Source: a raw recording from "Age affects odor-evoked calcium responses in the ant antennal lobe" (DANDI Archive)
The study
The authors image odour-evoked calcium signals in the antennal lobe of living clonal raider ants (Ooceraea biroi), and ask whether odour coding differs between young, nurse-like ants (about two weeks old) and older, forager-like ants (about two months old). Ants receive five general odorants or two alarm pheromones, at 3% or 48% in paraffin oil, or the solvent alone.

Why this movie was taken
It is one of many recordings in that collection, not chosen for what it shows. An 18-day-old worker (clonal line B, ie1-DsRed, ObirOrco-QF2, 15xQUAS-GCaMP6s) is given 48% 3-hexanone, a general odorant, triggered from 2.4 to 7.4 s. GCaMP6s reports calcium in Orco-positive olfactory sensory axons in the glomeruli. Right antennal lobe; up is lateral, right is anterior. Top row: mean of 4 planes 25-70 µm deep; bottom: 4 planes 85-130 µm deep. Left: fluorescence, contrast set per row; right: dF/F against the first 3 volumes (dark grey no change, brighter a rise, black a fall). 40 two-photon volumes, 1.21 s apart, 0 to 47.18 s; 0.385 µm per pixel. Only 8 of 33 planes are used. Planes are aligned in x and y only, so depth shifts can mimic changes; bleaching is uncorrected.

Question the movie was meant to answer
Does calcium in the antennal lobe change around the 3-hexanone stimulus, and if so where, when and for how long?

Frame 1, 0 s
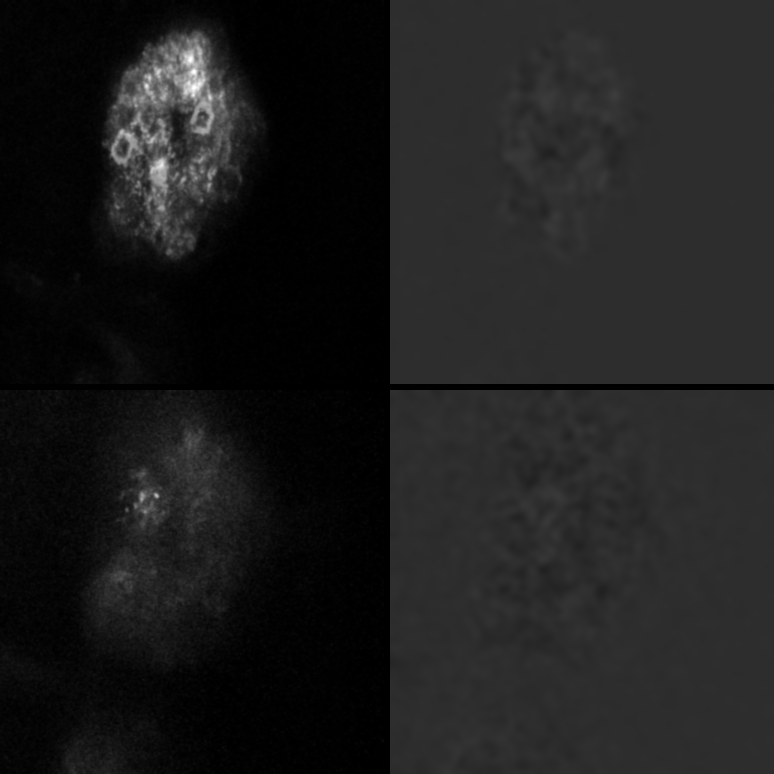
The axon terminals of olfactory sensory neurons fill this right antennal lobe, the first odour-processing centre of the ant's brain. The neurons sit in the antenna, where odorant receptors working with the co-receptor Orco turn odour binding into spikes. In insects generally, neurons sharing a receptor converge on the same glomerulus, so an odour's identity appears as a spatial pattern of active glomeruli; clonal raider ants have about 500. Spikes reaching the terminals open calcium channels, driving transmitter release onto projection neurons and local interneurons, which are unlabelled here. GCaMP6s therefore reports sensory input to the lobe. The coming 3-hexanone, a ketone given at high concentration, tests which glomeruli receive that input and for how long.

The lobe is now at rest, before the stimulus. In the shallower planes the axons form a dense glomerular mosaic, including two ring-like glomeruli whose terminals probably line the rim around a poorly labelled core. Deeper axons look dim apart from a punctate posterior cluster, probably because tissue scatters light. Resting brightness mixes axon density, GCaMP6s expression and basal calcium, so bright glomeruli are not necessarily active. dF/F shows only faint mottling, but this volume is part of its own baseline, so near-zero change is expected.

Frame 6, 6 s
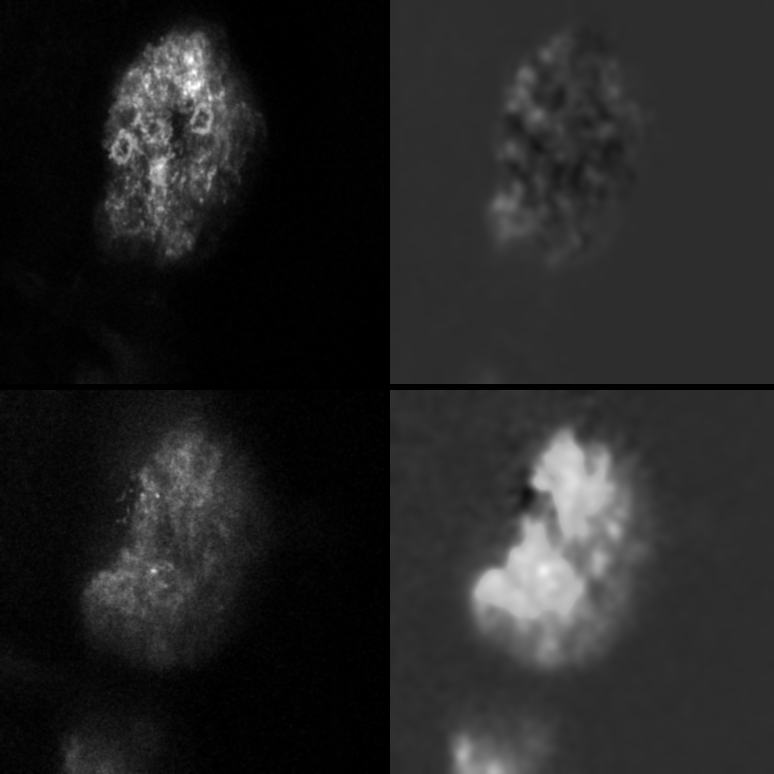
The sensory axons in the deeper lobe now carry a strong odour-timed input: GCaMP6s is flat until 3.6 s, rises by about 4.8 s and is much stronger at 6 s, while 3-hexanone is still on. The one-to-two-second lag after the trigger probably reflects mostly odour delivery to the antenna plus the indicator's rise time, since transduction and spike conduction are far faster.

Calcium climbs most in two deep domains, one lateral and one posteromedial, with weaker signal between and anterior to them. Each probably spans several glomeruli, perhaps because concentrated ketone recruits many receptor types, though plane averaging and scatter blur their borders. Shallow axons stay mixed except for a modest posteromedial rise, so the input is regional.

The deep posterior puncta change shape and dF/F falls there, while a third shallow ring becomes clearer. A small depth shift probably contributes, but alone it poorly explains such a broad, stimulus-timed rise. Labelled tissue medial to the lobe also brightens; its identity is uncertain.

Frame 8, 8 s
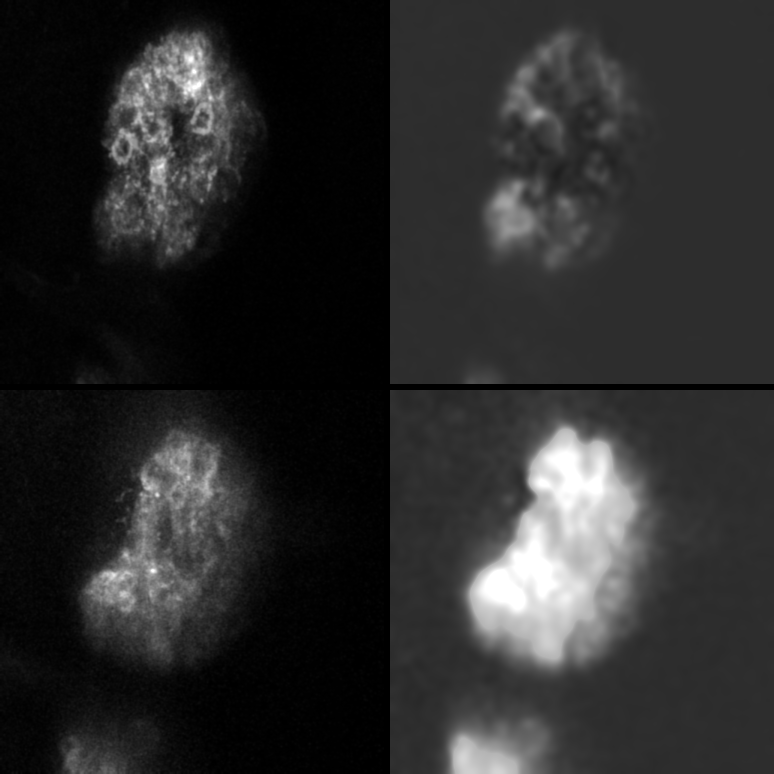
The sensory input keeps growing after the odour trigger ends: deep GCaMP6s climbs steadily, from about 1.5 times baseline above rest at 7.3 s to 2.2 times by 8.5 s, roughly a second past shut-off. Slow indicator decay alone could not produce a further rise, so ketone probably still reaches the antenna, with the same delivery lag as at onset, while GCaMP6s sums the ongoing spikes.

Calcium now fills the tissue between the two deep domains, joining them into one active territory. Terminals there had been rising since onset, but less and slightly later, so they are more likely weakly driven than newly recruited, though scattered light from strong neighbours could also contribute. The posteromedial terminals lead, at about three times baseline above rest. The lateral terminals now outline rounded glomeruli against the dimmer lobe.

The shallow posteromedial axons strengthen too, more than doubling, above the strongest deep site, so this cluster probably extends through depth. Posterior-lateral axons gain about 30%, while the ring-bearing band between them stays flat. The labelled tissue medial to the lobe brightens in step, and may be the edge of the opposite antennal lobe.

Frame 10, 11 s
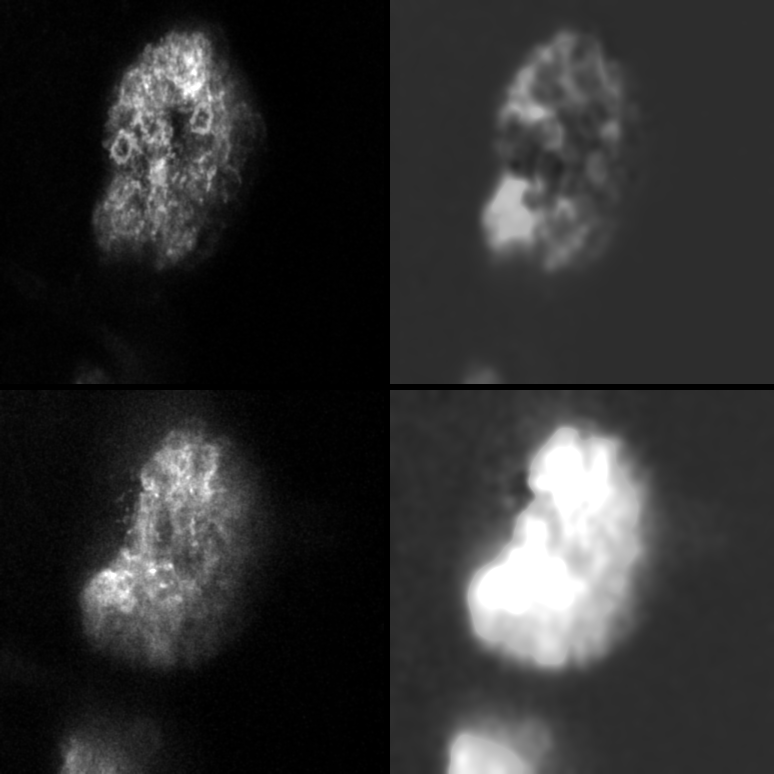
The sensory axons are still building calcium about 3.5 s after the odour trigger ended. Deep GCaMP6s goes on rising at almost the same rate through 9.7 and 10.9 s, and the one-to-two-second onset lag no longer explains this on its own. Probably ketone lingers in the airflow or on the antenna, or its receptor neurons keep firing after it clears; these axon signals cannot tell which.

Growth is largest in the established territories: the deep posteromedial terminals stand nearly five times baseline above rest, expanding anteriorly, and lateral terminals strengthen around their glomeruli. Calcium also rises along the deep anterior margin, either from weaker recruitment or scattered light. In the shallow lobe, the posteromedial cluster becomes a nearly uniform, sharply bounded patch. Posterior-lateral axons are now about 50% above rest and most other shallow axons creep up as well; only the ring-bearing band beside the cluster stays near baseline, perhaps because its receptors are little driven by this ketone or because presynaptic inhibition holds it down. The medial labelled tissue rises too. No recovery has begun.

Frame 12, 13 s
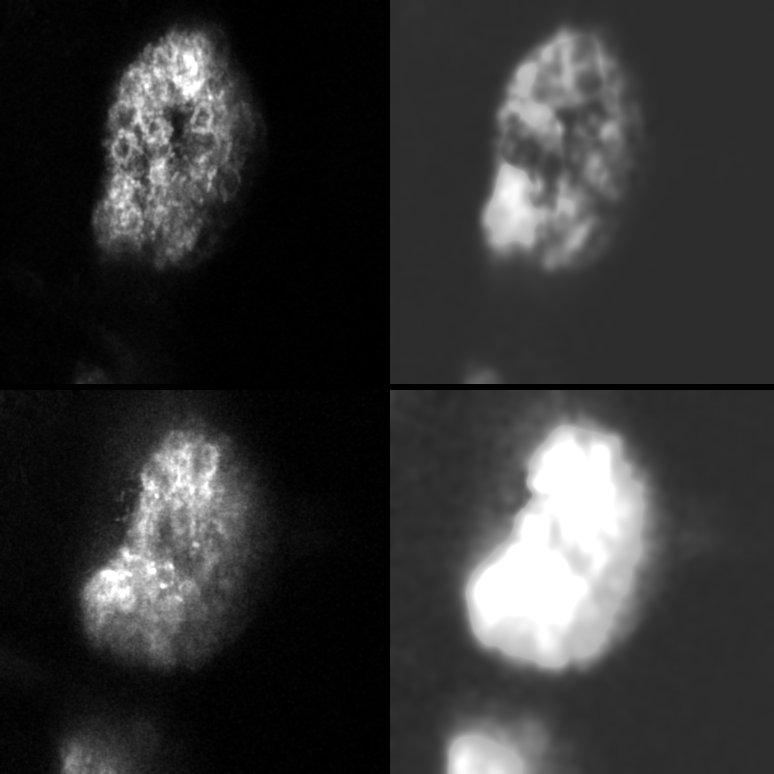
The sensory axons keep gaining calcium about 6 s after the odour trigger, and the input now spreads across the shallow lobe. The shallow posteromedial terminals rise by 12.1 s while neighbouring glomeruli largely hold their outlines, so this step is probably real, and they brighten again by 13.3 s to about four times baseline above rest. Lingering ketone or persistent receptor-neuron firing remains the likely drive.

Between 10.9 and 13.3 s the average shallow signal doubles, from about 30% to 60% above rest: the posterior-lateral patch broadens and anterior, lateral and medial axons all strengthen, while the ring-bearing zone rises least. More weakly tuned neurons may be joining in, but glomerular outlines start to change in the same volume, so a depth shift probably carries some of this step.

In the deep lobe, active territory spreads through and anterior to the lateral domain, its core now at the dF/F ceiling. Terminals along the anterior and medial margins keep brightening in parallel with the core, so no part of the deep lobe is recovering; scattered light may add to the margins. The labelled tissue medial to the lobe has levelled off, ahead of the lobe itself.

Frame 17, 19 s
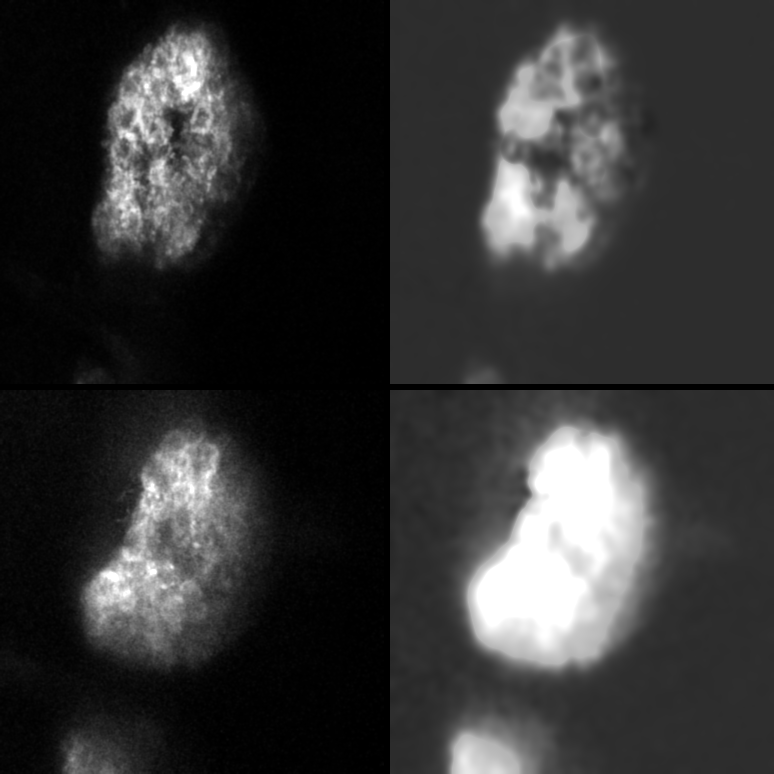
The sensory axons reach their peak and start to turn over in this interval. Deep calcium tops out near 16 s, about 8 s after the odour trigger, at roughly four to five times baseline above rest and more than six in the posteromedial core; by 19 s it has slipped by about a tenth. The dF/F ceiling hides this, but fluorescence shows it throughout the deep lobe, anterior margin included. GCaMP6s usually decays within a few seconds, so a turnover this gentle suggests calcium entry continues, through lingering ketone or prolonged receptor-neuron firing.

Shallow axons peak at about the same time, near 75% above rest, and sort into clearer territories, mostly by 17 s. The posterior-lateral patch broadens and still holds its maximum at 19 s, and terminals anterior to the posteromedial cluster join into a second patch while the cluster stays strong. The posterior ring-bearing band between them gains little, so drive remains graded. A sliver of the anterior edge falls slightly below baseline; the posterior ring also blurs, suggesting a small depth shift. The labelled tissue medial to the lobe is already declining from its earlier peak.

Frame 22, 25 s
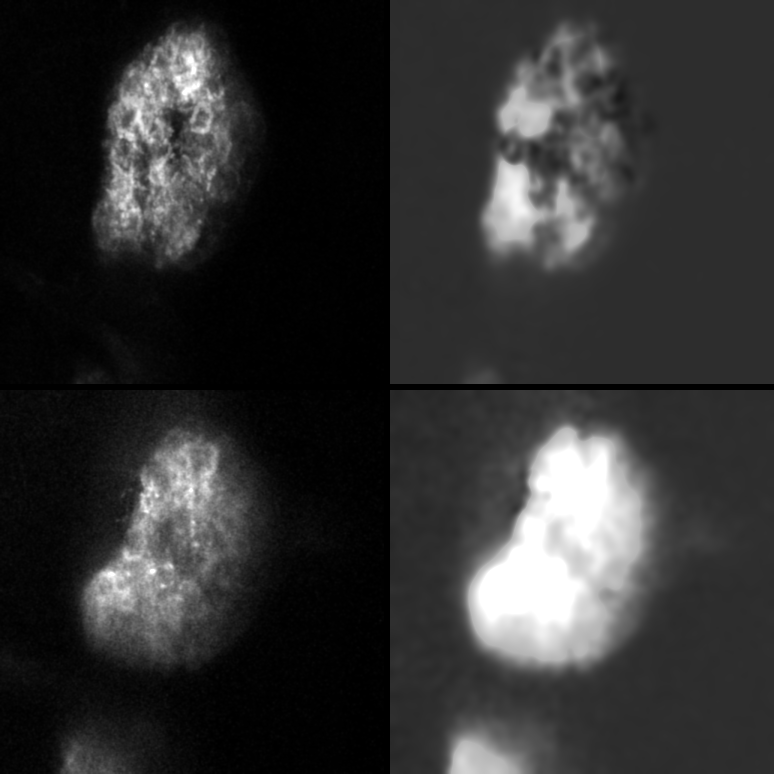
The sensory axons are in slow recovery about 18 s after the odour trigger ended, and the deep lobe recovers together. Deep calcium has lost about a quarter of its peak in nearly the same proportion everywhere: lateral and posteromedial domains, the tissue between them and the anterior margin. The margins and the gap lose brightness first on dF/F because they responded less and leave its ceiling sooner, while the posteromedial core stays at the ceiling although its fluorescence falls alike. This decline is much slower than GCaMP6s normally decays, so it probably follows a waning drive shared by many receptor types, either ketone clearing or their neurons ceasing to fire, with some bleaching.

Shallow axons are less uniform. The posterior-lateral patch contracts at its edges but its core keeps about nine-tenths of its peak, and the posteromedial cluster stays strong. The patch anterior to it thins, and lateral terminals have lost two-fifths of their gain or more. A few anterior-lateral terminals dip below baseline. Inhibition or bleaching may contribute, but the posterior ring keeps fading, so depth drift is likely. The medial tissue declines too, apart from a one-volume brightening at 23 s.

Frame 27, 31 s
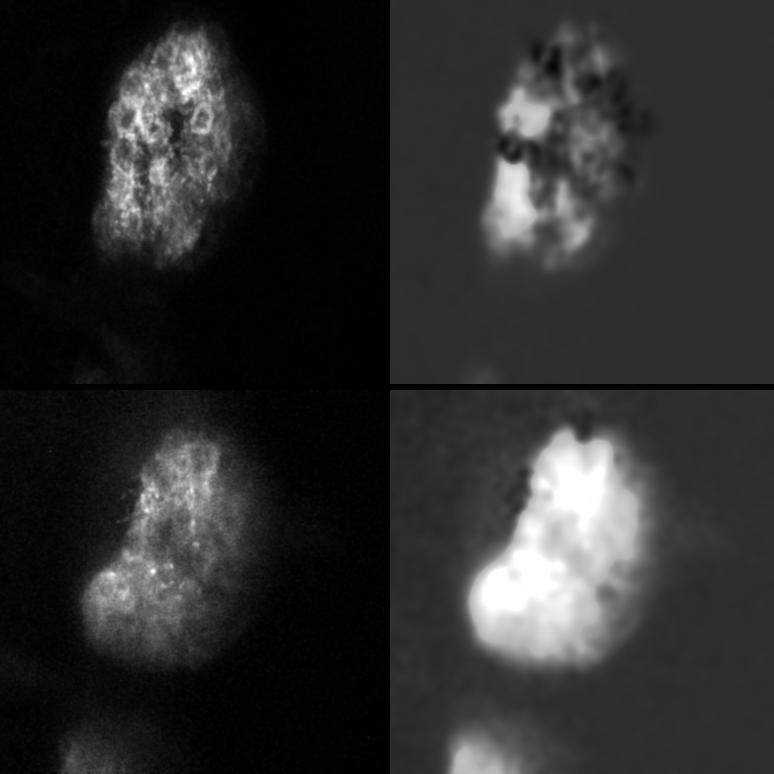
Recovery continues at an even pace about 24 s after the odour trigger ended, and deep calcium is now a little over half its peak. The lateral and posteromedial terminals and the tissue between and around them have all fallen to about 55% of their own maxima. The posteromedial terminals start leaving the dF/F ceiling by about 28 s and the saturated zone retracts toward a posterior core, but this marks where the response was largest rather than where recovery came last. Calcium still stays well above baseline across most of the deep lobe, so the fall remains far slower than GCaMP6s decay alone. It probably tracks a waning ketone supply or receptor-neuron firing; bleaching may add to it.

Shallow territories differ more: the posterior-lateral core keeps about four-fifths of its peak and the narrowing posteromedial cluster nearly two-thirds, while the patch anterior to it has lost over half. Several lateral terminals, shallow and at the deep lateral tip, fall below baseline from about 29 s. Such local dips fit a depth shift, since the posterior ring is dissolving, but inhibition remains possible. The medial tissue has faded to about two-fifths of its peak, ahead of the lobe.

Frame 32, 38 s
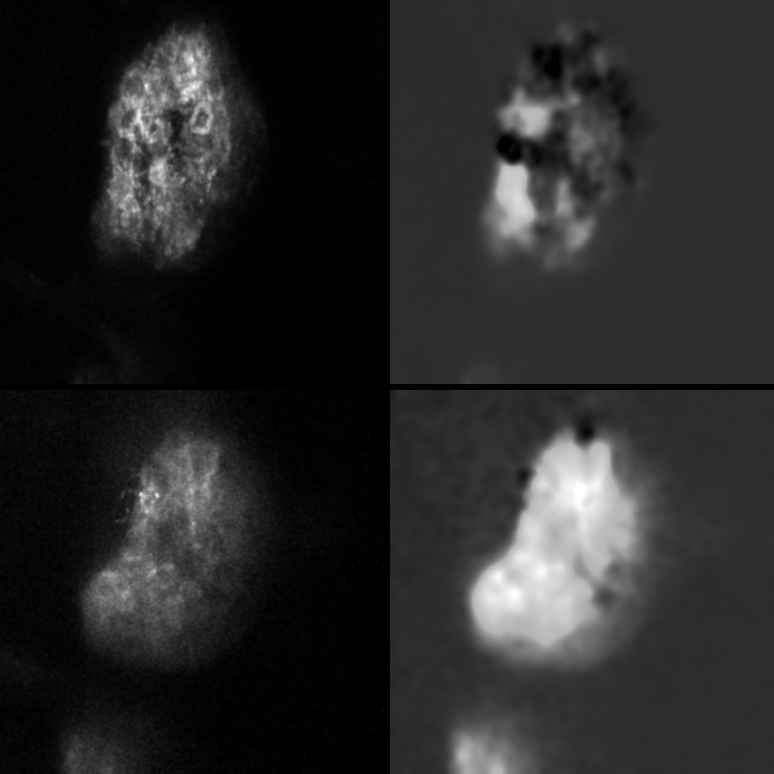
The sensory axons keep recovering about 30 s after the odour trigger, gradually and with no abrupt switch-off. In the deep lobe calcium is down to a little over a third of its peak. The saturated posteromedial zone breaks into a few small hot spots by about 35-36 s, and the lateral core shrinks to one. These are probably the most strongly driven glomeruli, previously hidden by the dF/F ceiling. A cleft cuts inward along the anteromedial margin by 38 s and partly separates the two domains; terminals there responded less to begin with and have lost only slightly more of their peak. Most of the deep territory stays well above baseline, so residual drive probably persists. The medial tissue loses a little more signal and stands at a similar fraction of its own peak.

Shallow axons follow the same downward course: the posteromedial cluster narrows but keeps nearly half its peak, while the posterior-lateral patch weakens to about half. The dips in the posterior band between them and in lateral terminals deepen steadily and cover almost a fifth of the shallow lobe. Slow depth drift is likely, since deep puncta also come back into view, but bleaching or lasting presynaptic inhibition could contribute.

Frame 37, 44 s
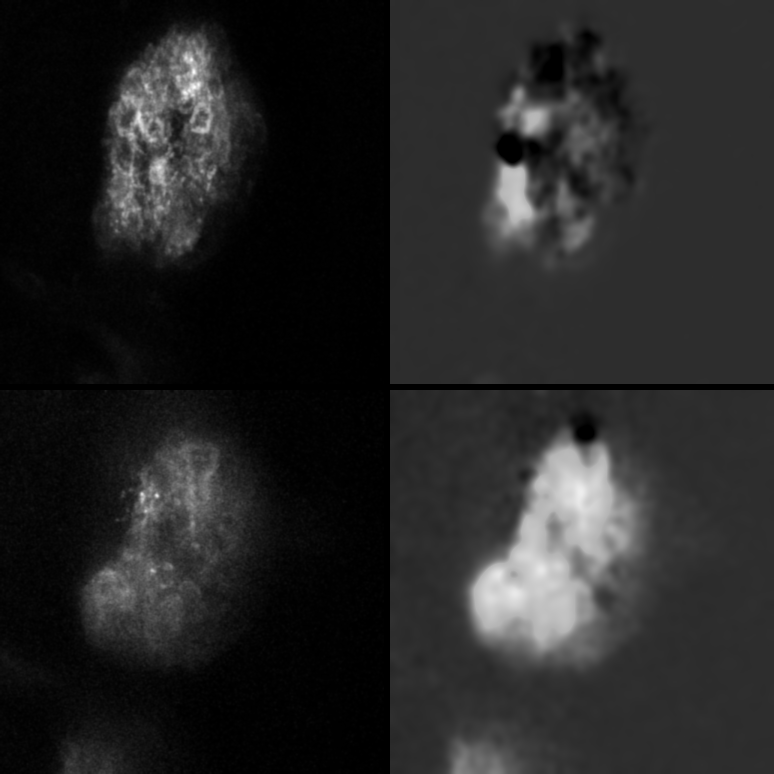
The sensory axons are still losing calcium about 36 s after the odour trigger, and the deep lobe is down to roughly a quarter of its peak. A gap opens between the lateral and posteromedial domains by about 40 s and widens, while the anteromedial cleft cuts further in and anterior terminals become patchy. The posteromedial hot spots fade, a notch starts to divide that domain, and raw fluorescence dims too. The fragments probably reveal groups of glomeruli that were driven to different strengths: terminals in the gaps responded less at peak and have faded in nearly the same proportion as their neighbours. Most of the deep territory nevertheless stays well above baseline, so recovery is incomplete.

In the shallow lobe, the posterior-lateral patch splits into small remnants while the narrowing posteromedial cluster stays strong, about one and a half times baseline above rest. The neighbouring dips persist and spread to about a quarter of the lobe, with no sign of rebound.

The medial tissue fades further, to about a fifth of its peak. A decline shared this evenly points to a common cause, probably a waning ketone supply or receptor-neuron firing, with some bleaching; the local dips need depth drift as well.

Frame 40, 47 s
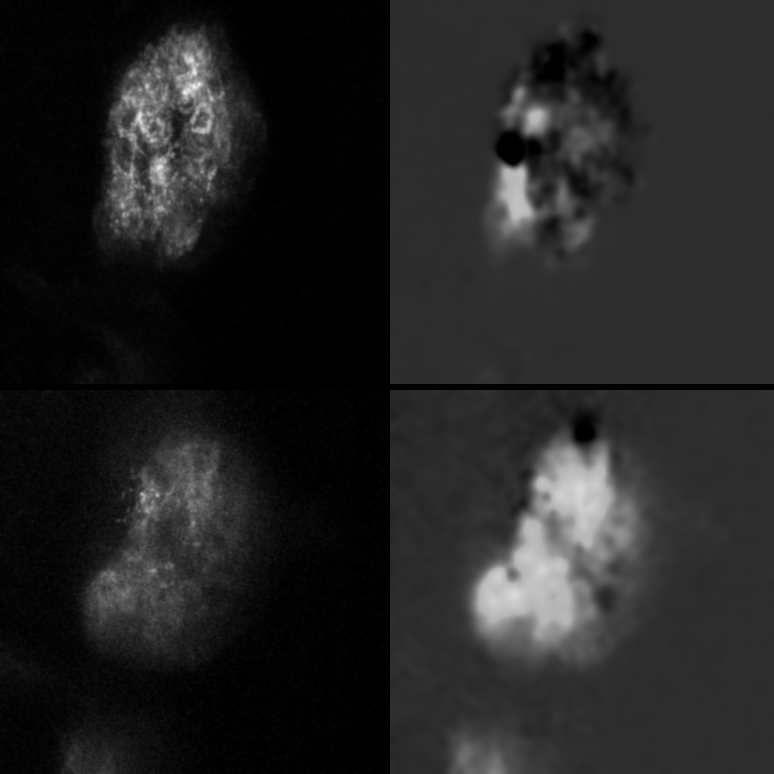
The sensory axons end the recording still partly active, about 40 s after the odour trigger, as calcium keeps falling slowly without levelling off. Deep axons retain about a fifth of their peak, nearly double their resting fluorescence. The gap between the lateral and posteromedial domains lengthens, leaving only a weak bridge. The posteromedial domain is pinched from both sides, separating a rounded posterior part from an anterior one. These are probably neighbouring groups of glomeruli that were driven to different strengths and fade in similar proportion. Pits along the posterior edge of the lateral domain lie beside shifting puncta, so depth drift probably deepens those.

The shallow posterior-lateral patch is reduced mainly to one spot, while the posteromedial cluster narrows but stays more than twice as bright as at rest. The average shallow axon is back near baseline, and the neighbouring dips now cover about a third of the lobe.

Overall, 3-hexanone evoked a broad but graded input that began within about 2.5 s, grew for some 8 s after shut-off, peaked near 16 s and then fell by half over about 17 s. Lingering ketone or prolonged receptor-neuron firing could explain this; one trial without a solvent control cannot separate them.

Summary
Olfactory sensory neurons carry odour signals from the antenna to glomeruli, where spikes open presynaptic calcium channels and GCaMP6s reports the resulting input. At rest, shallow axons formed a glomerular mosaic with ring-like members, while most deep axons were dim. After the 3-hexanone trigger (2.4 to 7.4 s), calcium rose by about 4.8 s across the deep lobe, most in lateral and posteromedial domains. It kept building after shut-off and peaked near 16 s, at about 4.5 times baseline above rest in the brighter deep axons. Shallow input was weaker and more graded, strongest in a posteromedial cluster, but spread over most of the shallow lobe by 13 s. Deep recovery began by 19 s, proceeded in similar proportion throughout, reached half-peak at about 33 to 35 s, and was incomplete at 47 s. Such slow decay probably reflects lingering ketone or prolonged receptor-neuron firing. Tissue also moved in depth: deep puncta faded during the response and partly returned as it waned, so displacement may have shaped some local rises and falls.

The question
Yes: calcium rises around the stimulus. Its onset is well timed, flat until 3.6 s, up by 4.8 s and strong at 6 s. The 11 and 13 s frames show where: throughout the deep lobe, then widely but more weakly in shallow axons. Fluorescence, which is not clipped like dF/F, places the peak near 16 s and shows a slow, even decline that outlasts the trigger by nearly 40 s, to the end of the recording. A second 3-hexanone recording from this ant gave the same deep pattern, smaller and peaking near 11 to 12 s; 48% ethanol gave at most about 10% in the lobe, so the response is not a general effect of odour delivery. The ethanol recording ended 13 to 19% below its start, so bleaching and drift can explain only part of the fall here. Depth shifts, plane averaging and the lack of a solvent control leave the exact duration and individual glomeruli unresolved.

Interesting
1. The axons stay active long after the trigger. This could mean ketone retention or persistent firing; in flies, some sensory-axon responses outlast odour pulses verified to end sharply (PMC5960692). I am fairly sure of a prolonged signal, less so of its cause. Its uniform fractional decline favours one shared cause, such as odour clearance. Measuring odour at the antenna with a photoionisation detector, alongside sensillum recordings and solvent trials, would test this.

2. The darkest shallow dip at 38 and 47 s lies where a ring-like glomerulus stood at 0 s and has since disappeared. The deep lateral dip likewise overlies an initially bright spot. Similar dark patches form under ethanol, without a strong response. This favours loss from the imaged planes over presynaptic inhibition, with moderate confidence. Registering all 33 planes in three dimensions would test it; if dips persist, block GABA receptors.

3. The labelled tissue medial to the lobe brightens with it but peaks earlier, near 12 s, and fades sooner. If it is the opposite antennal lobe, both antennae probably received odour, perhaps not equally. Its identity is uncertain and it lies at the field's edge. Wider anatomical imaging, then stimulating or removing one antenna, would show whether the input is bilateral.

